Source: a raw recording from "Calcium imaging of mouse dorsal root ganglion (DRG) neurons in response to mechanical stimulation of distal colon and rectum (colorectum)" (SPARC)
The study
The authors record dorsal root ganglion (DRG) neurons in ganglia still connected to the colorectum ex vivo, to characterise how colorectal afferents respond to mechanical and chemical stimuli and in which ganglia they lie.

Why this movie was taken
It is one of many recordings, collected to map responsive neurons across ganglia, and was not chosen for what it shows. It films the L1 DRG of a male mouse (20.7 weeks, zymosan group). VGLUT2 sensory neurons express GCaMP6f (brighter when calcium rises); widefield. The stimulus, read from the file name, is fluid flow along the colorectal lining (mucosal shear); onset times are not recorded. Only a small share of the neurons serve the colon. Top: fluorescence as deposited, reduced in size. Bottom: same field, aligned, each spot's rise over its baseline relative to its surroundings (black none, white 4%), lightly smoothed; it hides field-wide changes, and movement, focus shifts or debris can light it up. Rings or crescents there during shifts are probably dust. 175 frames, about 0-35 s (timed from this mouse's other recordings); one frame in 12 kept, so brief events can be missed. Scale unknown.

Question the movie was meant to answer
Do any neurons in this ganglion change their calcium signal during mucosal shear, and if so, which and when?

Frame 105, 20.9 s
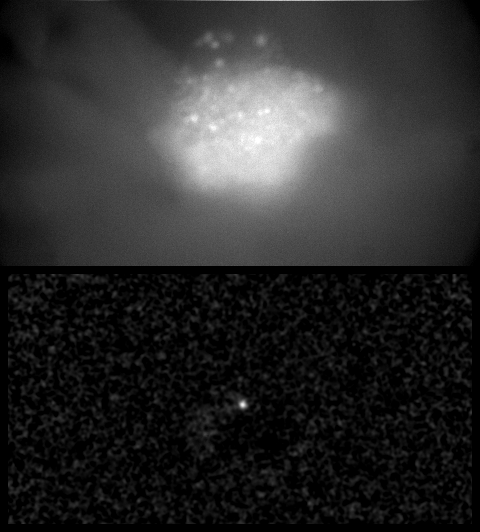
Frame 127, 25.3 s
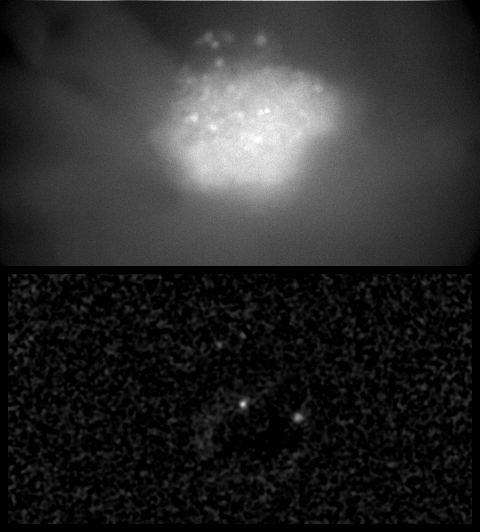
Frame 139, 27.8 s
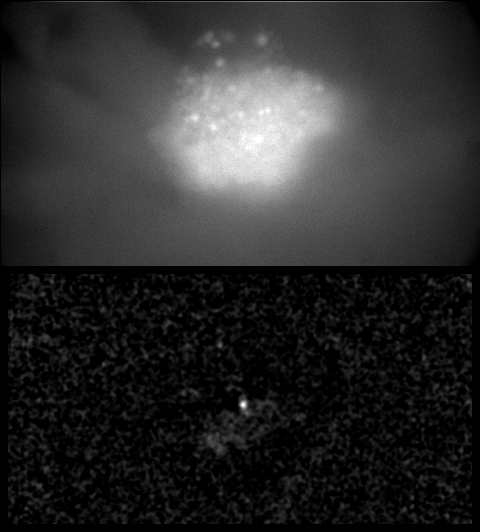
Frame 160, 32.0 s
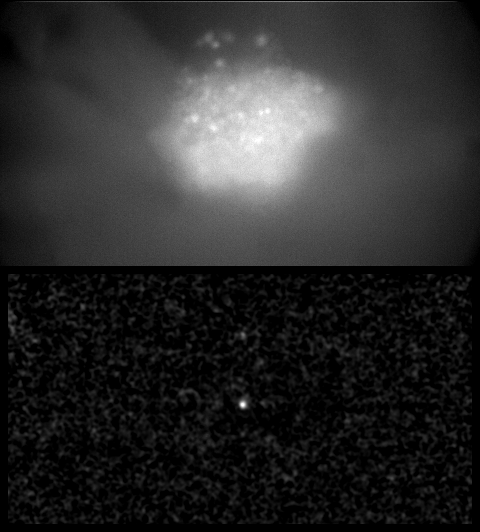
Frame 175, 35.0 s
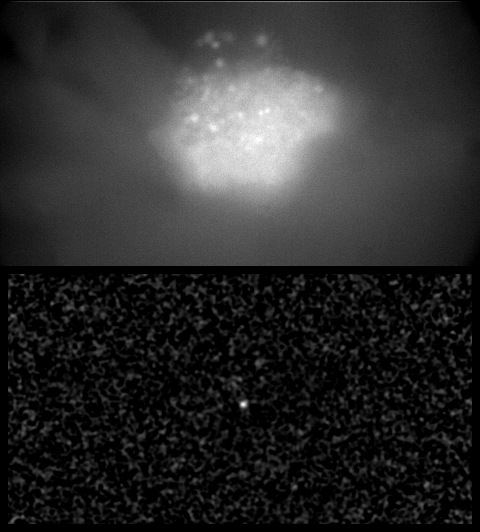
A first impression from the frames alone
One neuron switches on abruptly and keeps its calcium raised for at least 14 s. Seen: the site is blank at 19.9 s, faint at 20.1 s, compact by 20.5 s and near peak at about 21.5 s. It then stays raised to the last frame, with dips that recover, while the movement patches around it appear and vanish. Established: passive clearance of one calcium load should only fall. Inference: the cell probably keeps spiking, as a slowly adapting afferent or by ongoing discharge. An intrinsic plateau or calcium release from stores is also possible. It is the only clear signal here that never ends, and the summary's best shear candidate, but flow onset is unknown.

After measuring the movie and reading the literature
Sensory neuron stays on, not clearly flow-driven
One sensory nerve cell in a mouse spinal ganglion brightened within about a second and stayed bright for at least 14 seconds; it came on again in one other fluid-flow recording, but only after flow-related movement had stopped, so a direct response to the flow is doubtful and whether the flow causes it at all is untested.

One neuron deep in this L1 ganglion does what the first reader described. It rises 3% by 20.5 s, peaks at 5% at 21.5 s and is above baseline in all 73 frames after frame 102, with no net decay. The step is in the deposited pixels without registration or smoothing, so the processing did not create it. None of 29 other somata steps likewise. The dips that recover are less secure: they exceed static cells, but one recovery coincides with movement and the trace is no noisier than static cells in the still window.

What keeps calcium up was not tested. There is no electrical recording, no nerve block, and only one frame in 12. By inference it is repetitive spiking: passive clearance at the slowest half-decay measured here would leave 0.6%, against 3.7% seen, and the same group reports that firing above 0.5 Hz sums into a raised baseline. A spike-free plateau remains possible.

Whether shear drives it was also not testable, because valve times are absent. Tissue movement serves as a rough clock. The onset here comes about 15 s after movement begins. In the Lyr2 shear recording the same neuron appears at about 34.5 s, some 6 s after movement stopped, and the file ends before its duration can be seen. So neither of two onsets is prompt. Three of eight tracked somata were active in all four L1 movies, and two of eight before any movement in each shear movie, which shows that firing not tied to the stimulus is present in this ganglion.

Evidence against that reading must be stated. The target was never active before movement, was silent in both distension movies, and four of eight tracked somata, itself included, were active only in shear movies. For the target, two of two against none of two has a one in six chance. I therefore put no role for shear at about 60%, not higher.

Long plateaus are not unique: elevations of 8-14 s occur at five other sites in three of five other movies, including a saline mouse, but none in the other two, and this one is the longest counted. My first count of five in five was wrong.

The nearest paper opened, PMC11017743, shows ongoing discharge raising DRG soma calcium in inflamed mice, proved by lidocaine. The source paper explains summation but, in the text read, not such a cell; its figures could not be viewed. What is left is one example, and a caution that a late bout during flow could be scored as a mucosal afferent. Valve logs, repeats, full-rate traces and nerve block would decide it.

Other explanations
1. Slowly adapting shear (mucosal) afferent, the reader's candidate. For: active in 2 of 2 shear and 0 of 2 distension movies. Against: 0 of 2 onsets prompt; one came after movement stopped. About 15%; valve times absent.
2. Delayed effect of shear (sensitisation, slow muscle or chemical change). For: both onsets late; 4 of 8 tracked somata active only in shear movies. Against: 2 onsets, about 15 and 30 s after movement began; those somata do not fire together. About 25%.
3. Intrinsic calcium plateau or store release without spiking (a cause of persistence, separate from timing). The 0.2 s sampling cannot exclude it; the dips that recover are only partly secure. About 20%.
4. Motion, focus, dust or processing. Against: unregistered raw pixels show it, 0 of 29 static somata step, round spot, same cell in a second recording. About 3%.
5. Neuron not serving the colon: compatible with the preferred reading; not testable here.

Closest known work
Nearest: PMC11017743 (opened, passages): spontaneous activity of L4 DRG neurons in vivo with GCaMP6s in inflamed mice; lidocaine silences it and reveals the true baseline calcium. Same: ongoing discharge keeps soma calcium raised. Differs: L4, in vivo, with the causal nerve block that is missing here.
PMC6513768 (opened): same group, lumbosacral DRG, same shear stimulus, summation above 0.5 Hz; evoked responses only in what I read.
PMC7991386 (opened): same method, T12-L2 included; no ongoing discharge in what I read.
PMC6288476, PMC12401814: search hits, not opened.
Left as new: only one example, in an ex vivo L1 ganglion still joined to the colorectum, of a plateau of at least 14 s whose two onsets did not follow flow start.

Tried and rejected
Corrected: my first draft said long plateaus occur in other cells in all 5 other movies (9-19 s); that used a display threshold. Measured at half height on the deposited pixels it is 3 of 5 movies, 8.2-13.8 s, so the target is the longest of 33 events counted, some of which are drifting debris or dust (L2 sites near the top left; main sites 140,185 and 167,354 at frames 63-71).
Motion or focus explanation of the step: rejected.
Lyr1 and Lyr2 shear as one event seen by two cameras: rejected; ganglion brightness r 0.16, different event times.
Response to distension steps: none seen, on against off 99.87/100.00 and 100.09/100.15%; step edges were found incompletely, so approximate.
Curved filament ending at the cell in Lyr2 shear, frames 165-173: probably a displaced tissue edge, as a similar curve lies elsewhere; not tested. It makes the slow rise before frame 173 untrustworthy.

